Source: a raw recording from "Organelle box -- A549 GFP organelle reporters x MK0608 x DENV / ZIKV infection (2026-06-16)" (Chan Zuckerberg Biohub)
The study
Live human A549 lung adenocarcinoma cells carrying one GFP organelle marker and one mCherry virus reporter are filmed in 3D on a spinning-disk confocal, with or without dengue or Zika virus, and with MK-0608 (an inhibitor of viral genome replication) or DMSO vehicle.

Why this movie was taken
It is one of 16 fields from well D6 (Zika virus plus 30 µM MK-0608), in a collection comparing infection and drug arms; it was not chosen for what it shows. Top left: GFP-G3BP1, a stress granule marker (archive maximum projection, possibly not the cells' whole depth). Top right: label-free phase, one plane. Bottom left: mCherry pAL17, a ZIKV translocation sensor; from general knowledge, not the record, such sensors are ER-anchored and move to the nucleus when cut by viral protease. Bottom right: merge, GFP green, mCherry magenta. 0.353 µm per pixel. Four frames, at 0, 6, 12 and 18 h after the first; filming began a few hours after virus addition (exact time and dose not given). Cells can move, divide or detach unseen between frames. Gamma 0.7, fixed contrast; bright parts can saturate. No bleaching, drift or focus correction.

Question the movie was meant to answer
Do the distributions of G3BP1 and the Zika sensor, or the cells' shape and number, change over 18 h with virus and MK-0608, and if so in which cells and when?

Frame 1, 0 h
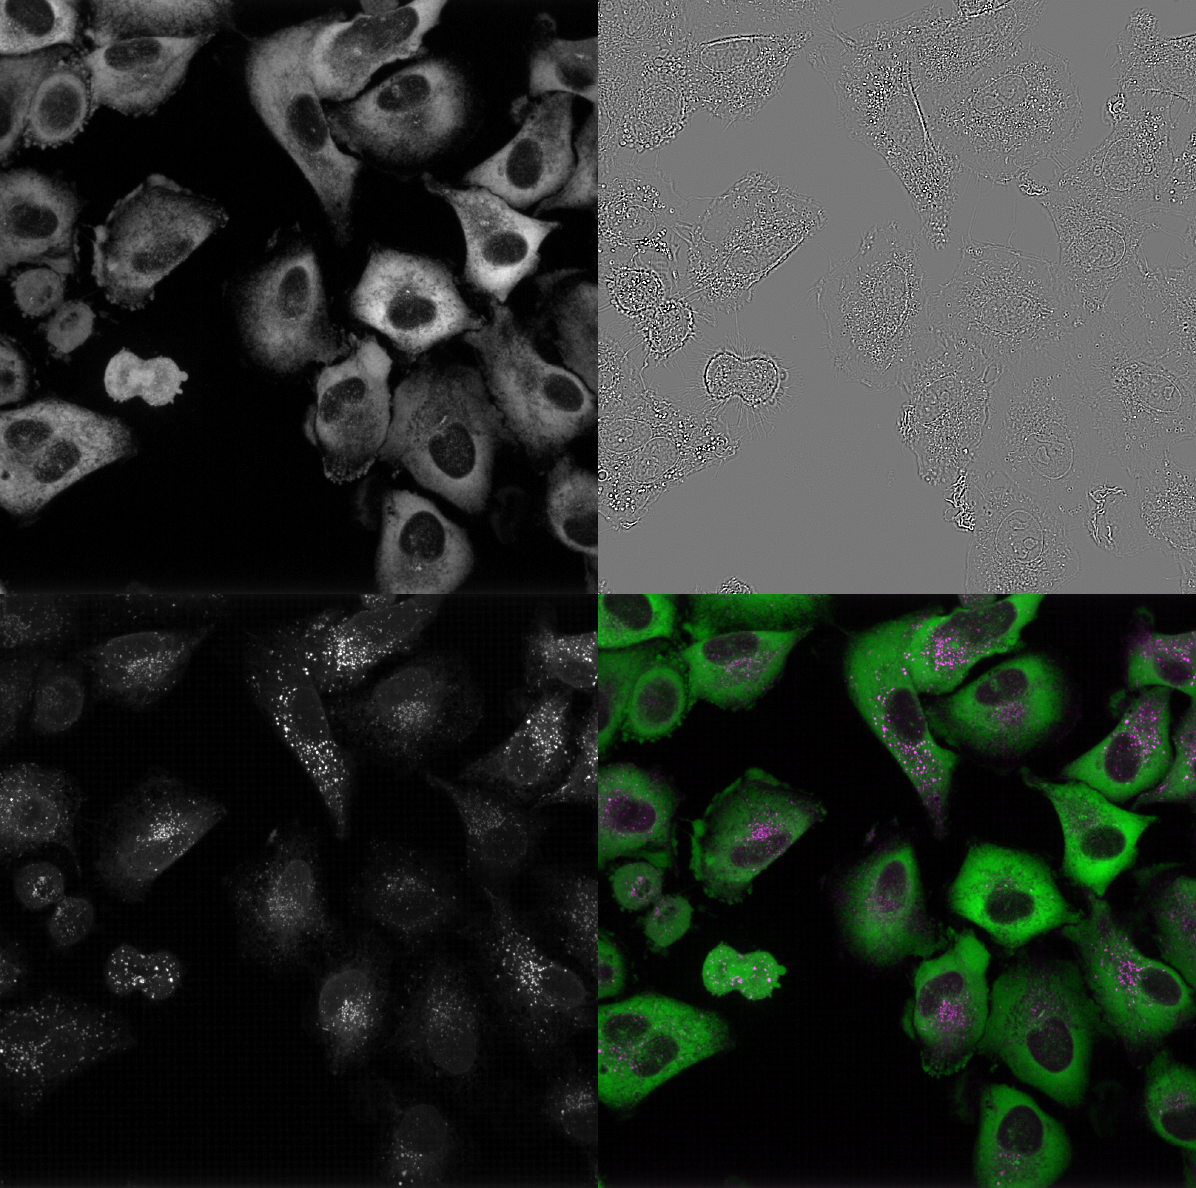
These A549 cells carry two readouts of Zika infection. GFP-G3BP1 is an RNA-binding protein that normally spreads through the cytosol; when stress stalls translation, it condenses with untranslated mRNA into stress granules. In other work, flaviviruses often suppress this response. The pAL17 sensor should stay ER-anchored until the viral NS2B-NS3 protease cuts it and mCherry enters the nucleus. MK-0608, a nucleoside analogue, should block the viral polymerase: incoming genomes could still be translated but not amplified, so little protease should accumulate. The film tests whether the cells then stay in their baseline state.

At this point, hours after virus addition, the cells look largely unstressed. G3BP1 fills the cytoplasm smoothly and is mostly kept out of nuclei, without clear stress granules. Its level varies between cells, probably from uneven expression. The sensor has two pools: a faint cytoplasmic mesh that also outlines nuclear envelopes, as an intact ER-anchored protein should, and much brighter puncta clustered beside the nucleus. Uninfected cells of this line show the same puncta, so they are not a sign of virus; they may be lysosomes or aggregates holding mCherry. Several nuclei carry a faint sensor haze, again as in uninfected cells, so only a later rise would suggest cleavage. Most cells are spread and attached, and one rounded, dumbbell-shaped cell is in cytokinesis, so the population is still proliferating. Two small, round neighbours are probably recent daughters. Nothing here identifies which cells are infected.

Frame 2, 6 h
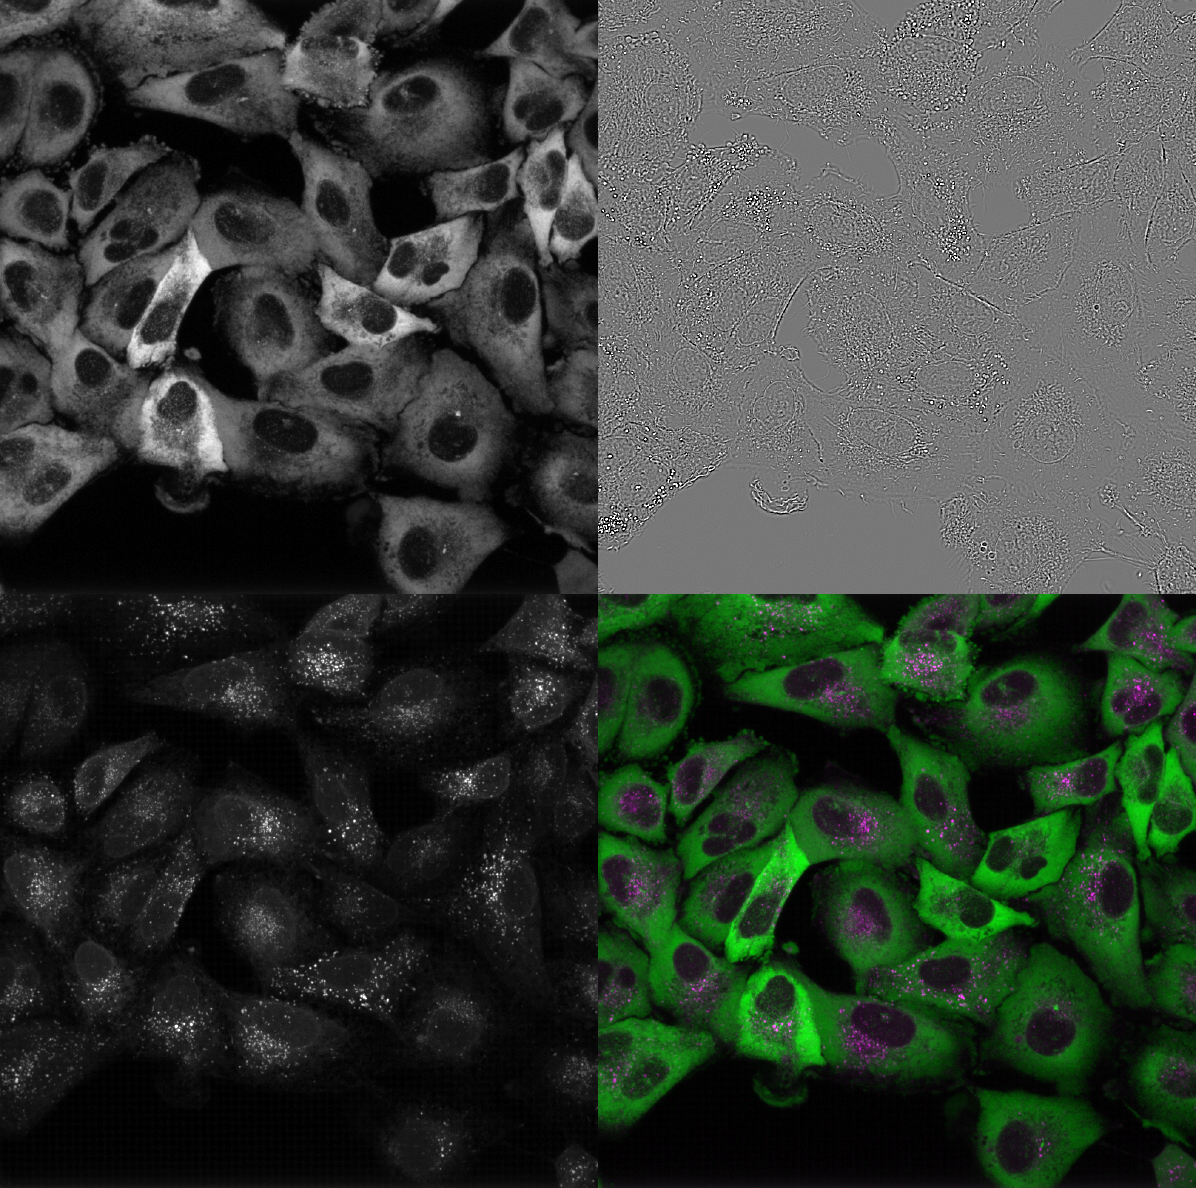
Over these six hours the population grows and spreads without a visible antiviral stress response. Cells and their processes now occupy much of the open space, with roughly mid-thirties cells in view against mid-twenties before. Several neighbours keep their places, so the field has not simply shifted. A549 cells typically double in about a day, so division alone probably cannot account for this gain, and migration from outside likely contributes. The dividing cell is gone; its daughters have presumably flattened, but cannot be traced.

G3BP1 stays diffuse and excluded from nuclei. The few compact, brighter cells probably reflect higher expression or greater thickness, and the lone dot beside one nucleus follows a similar bright structure there at 0 h, so neither indicates stress granules. The sensor remains in juxtanuclear puncta, and nuclear haze stands no further above the surrounding cytoplasm than in uninfected cells, giving no evidence of protease accumulation. That fits blocked replication, but also uninfected cells or too early a time. A few cells have lobed or paired nuclei; uninfected cells of this line do too, so this is not a sign of infection.

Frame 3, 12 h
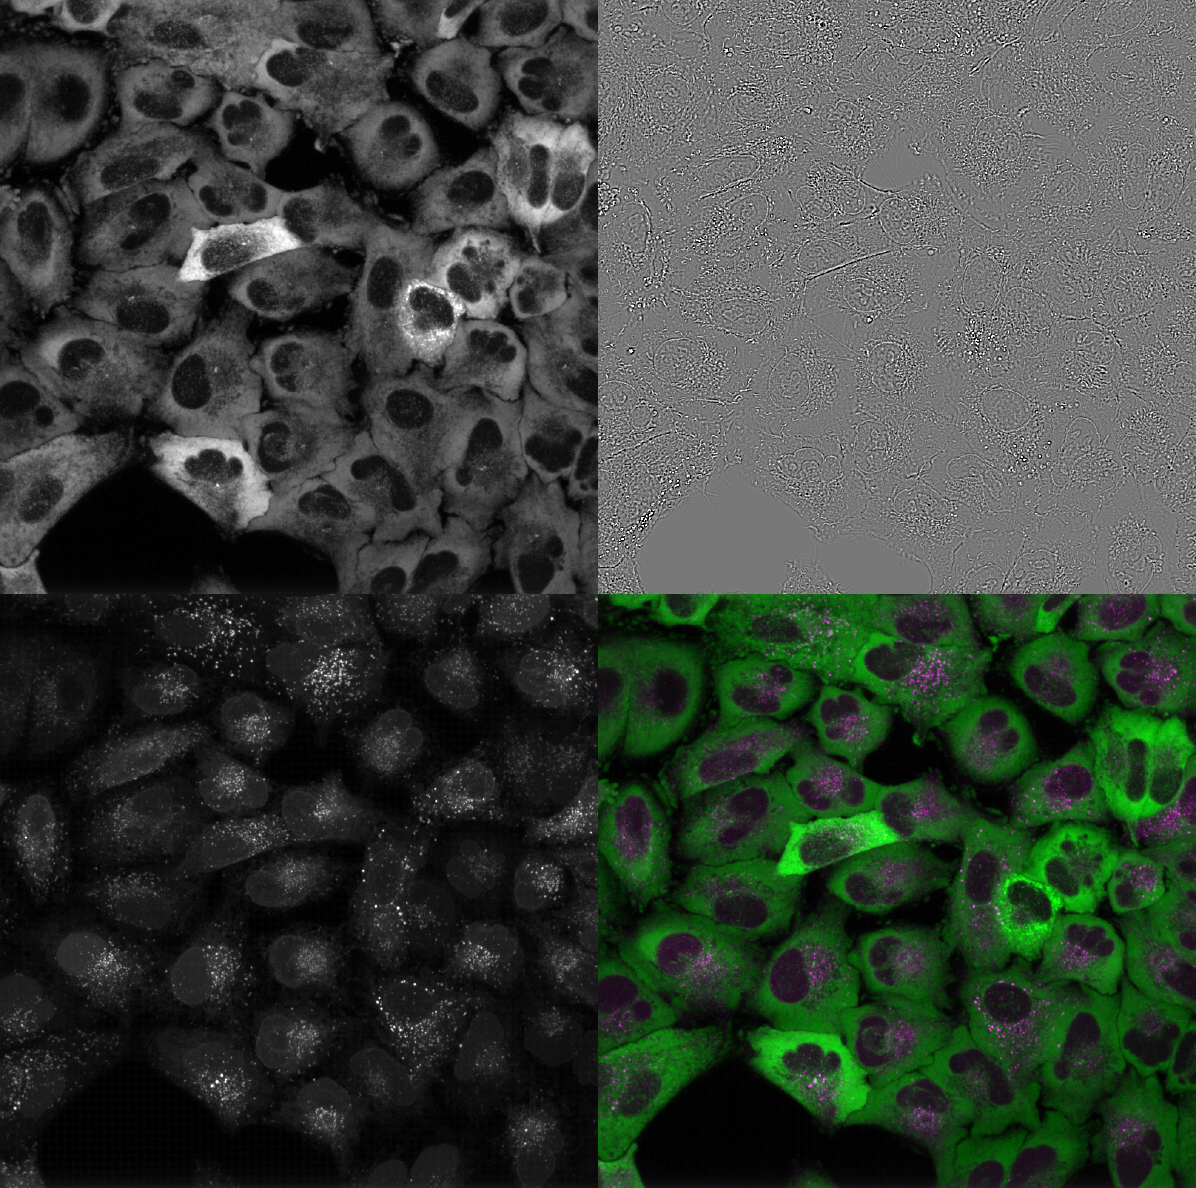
Viral protease now appears to be cutting the Zika sensor in a subset of cells, despite MK-0608. In about a third of the measurable nuclei, smooth mCherry stands well above the surrounding cytoplasm, against fewer than a tenth at 6 h. Both halves of the change fit cleavage: nuclei gain signal while the contrast with the cytoplasmic ER pool increases. Uninfected companion fields, with or without MK-0608, show no such shift at this time, so drug toxicity or drifting free mCherry are unlikely explanations. An infected field given only vehicle already shows it in most nuclei, so the drug may be slowing infection without stopping it, although fields and wells vary. Puncta persist beside filled nuclei.

More nuclei now look indented, kidney-shaped or multilobed, often cupping the region where sensor puncta gather. Equally lobed nuclei are common in uninfected cells of this line, especially where they are crowded, so the shape does not report infection here. In breast cancer cells, vimentin gathered in the concavity deforms nuclei (PMC11647624); something similar could act in these.

G3BP1 stays diffuse in nearly all cells, so there is no general stress granule response. One compact, bright cell has granular cytoplasmic G3BP1, but its nucleus holds little sensor, so this may be another stress, or crowding in a contracting cell, rather than infection. The sheet has become more crowded without obvious widespread cell loss, leaving one main gap.

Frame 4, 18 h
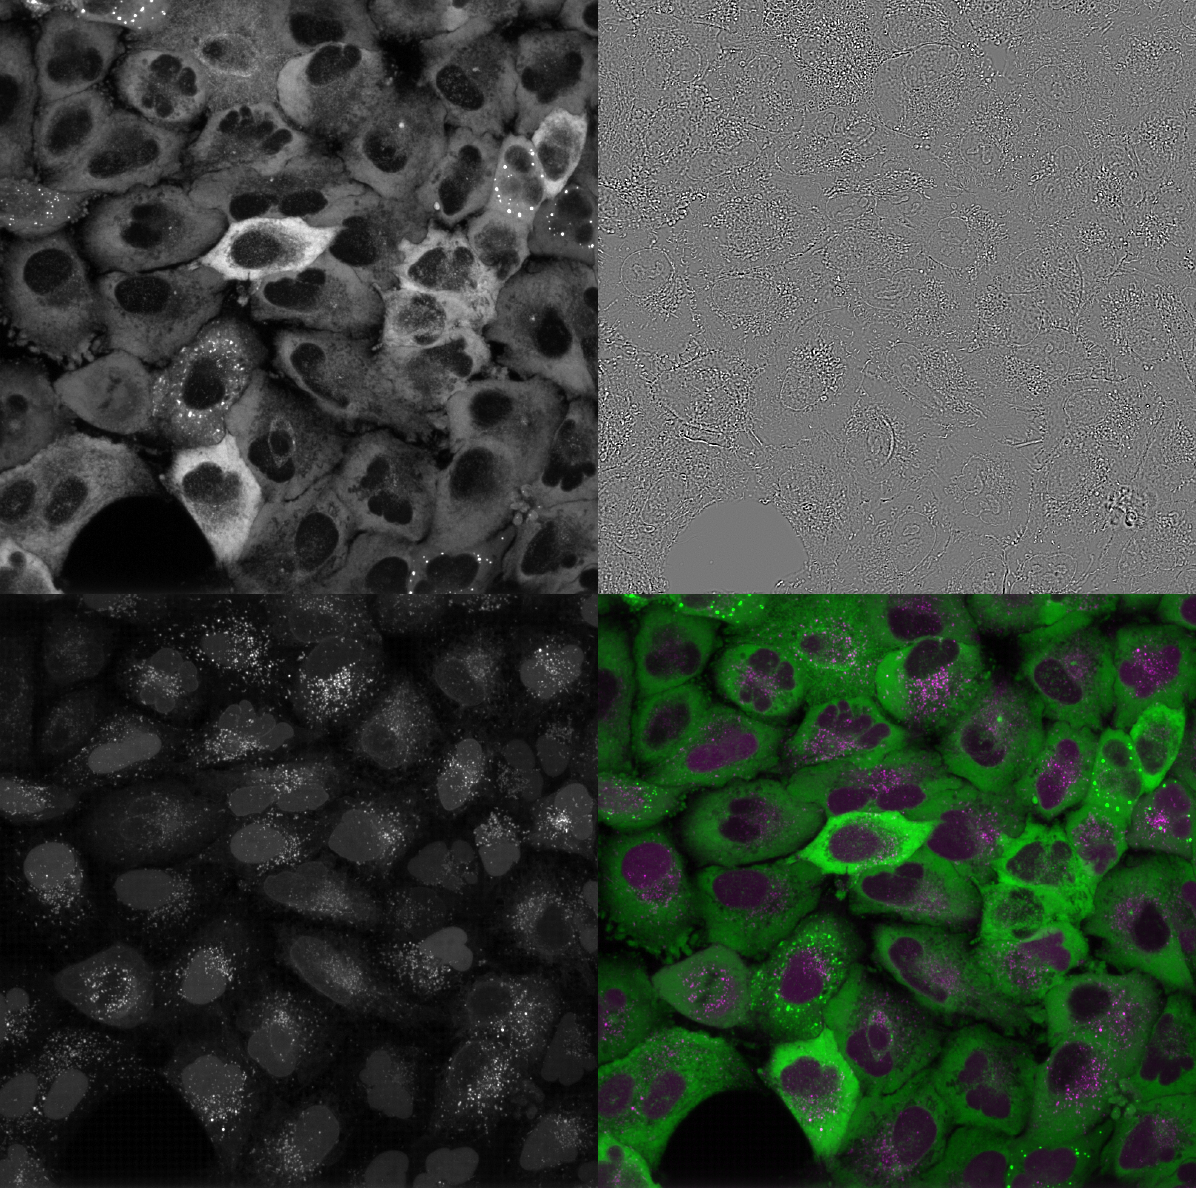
A minority of cells now mount a stress granule response while sensor release becomes widespread. G3BP1 has condensed into discrete cytoplasmic granules in about six scattered cells: one near the remaining gap has many around its nucleus, others have fewer, larger dots. Their neighbours stay diffuse, so the trigger acts cell by cell. Uninfected cells given the same drug form no such granules, which makes drug toxicity unlikely and infection the probable trigger. Viral double-stranded RNA probably activates PKR, which stalls translation; in A549 cells Zika raises eIF2α phosphorylation through PKR after 12 h, peaking near 24 h (PMC10653888).

Over half of the measurable nuclei now hold smooth mCherry well above their cytoplasm, strengthening the case for viral protease activity and incomplete block by MK-0608. A vehicle-treated infected field has brighter nuclei and granules in far more cells, consistent with the drug delaying infection. Most granule-bearing cells have sensor-filled nuclei, but most sensor-positive cells lack granules, fitting viral suppression, a transient response, or granules that form only some time after sensor release. A cell standing where the compact granular one was at 12 h has bright but much smoother G3BP1 and little nuclear sensor; if it is the same cell, its granularity was temporary.

Lobed nuclei persist. Cells have filled much of the remaining space, and one cell without a nuclear boundary is in mitosis, with its chromosomes lined up as a metaphase plate, so division continues. A small blebbed cluster may be a dying cell, but there is no widespread loss.

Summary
These A549 cells report two linked processes: viral protease should cut the ER-anchored Zika sensor and send mCherry into the nucleus, while stalled translation should gather G3BP1 into stress granules. MK-0608 should limit both by blocking genome replication. At 0 h G3BP1 was diffuse, the sensor lay in bright juxtanuclear puncta and a faint ER-like pool with slight nuclear haze, and one cell was dividing. By 6 h the population had grown from about mid-twenties to mid-thirties, probably through division and migration, with little change in either reporter. By 12 h about a third of measurable nuclei held sensor well above their cytoplasm, and by 18 h over half, when about six scattered cells held G3BP1 granules and most stayed diffuse. The sheet was nearly closed, without widespread loss. Uninfected companion fields, with or without drug, show neither widespread sensor release nor clear granule-filled cells, while a vehicle-treated infected field shows both earlier and more strongly. The likeliest reading is infection slowed but not stopped by the drug, although viral replication was not measured.

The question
Yes, all three change, at different times. Cell number and coverage rise mostly from 0 to 12 h, coverage from just over half the field to nearly nine tenths. Lobed nuclei become more noticeable as cells crowd, but uninfected cells have them too, so nuclear shape does not answer the question. The sensor shifts into some nuclei at 12 h and many at 18 h. G3BP1 forms clear granules only at 18 h, in about six scattered cells, most with sensor-filled nuclei; one compact cell was granular at 12 h. The movie answers what changes clearly, but in which cells and when only partly: six-hour gaps prevent tracking most cells and timing each onset. This field alone cannot assign cause. Companion fields link sensor release and granules to virus rather than drug, but with few fields and wells, and no independent infection marker, the size of the drug's effect remains unmeasured.

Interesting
1. Sensor release appears despite 30 µM MK-0608. Mean nuclear filling here at 18 h lies between uninfected and vehicle-treated infected cells, and a second drug-treated field has fewer filled nuclei than this one. Either some replication escapes the drug, or protein made from incoming genomes slowly cuts the sensor. Confidence in a virus-linked change is good, in the mechanism low. Test: measure viral RNA and NS3 per cell over time, across drug doses.

2. Granules do not follow G3BP1 abundance. At 18 h several of the brightest cells stay diffuse, some with sensor-filled nuclei, while dimmer ones have granules, so overexpression alone is an unlikely trigger. PKR activation, or time since infection, could differ between cells. Confidence is moderate. Test: film every few minutes, stain phospho-eIF2α and dsRNA, and use PKR-knockout cells.

3. Sensor puncta exist at 0 h, persist beside filled nuclei and are just as plain in uninfected cells. They may be lysosomes holding acid-resistant mCherry, so only part of the signal would report cleavage. Confidence is good that they are not viral, moderate about lysosomes. Test: label LAMP1 and ER, and compare a cleavage-resistant sensor, with blotting for the cut product.

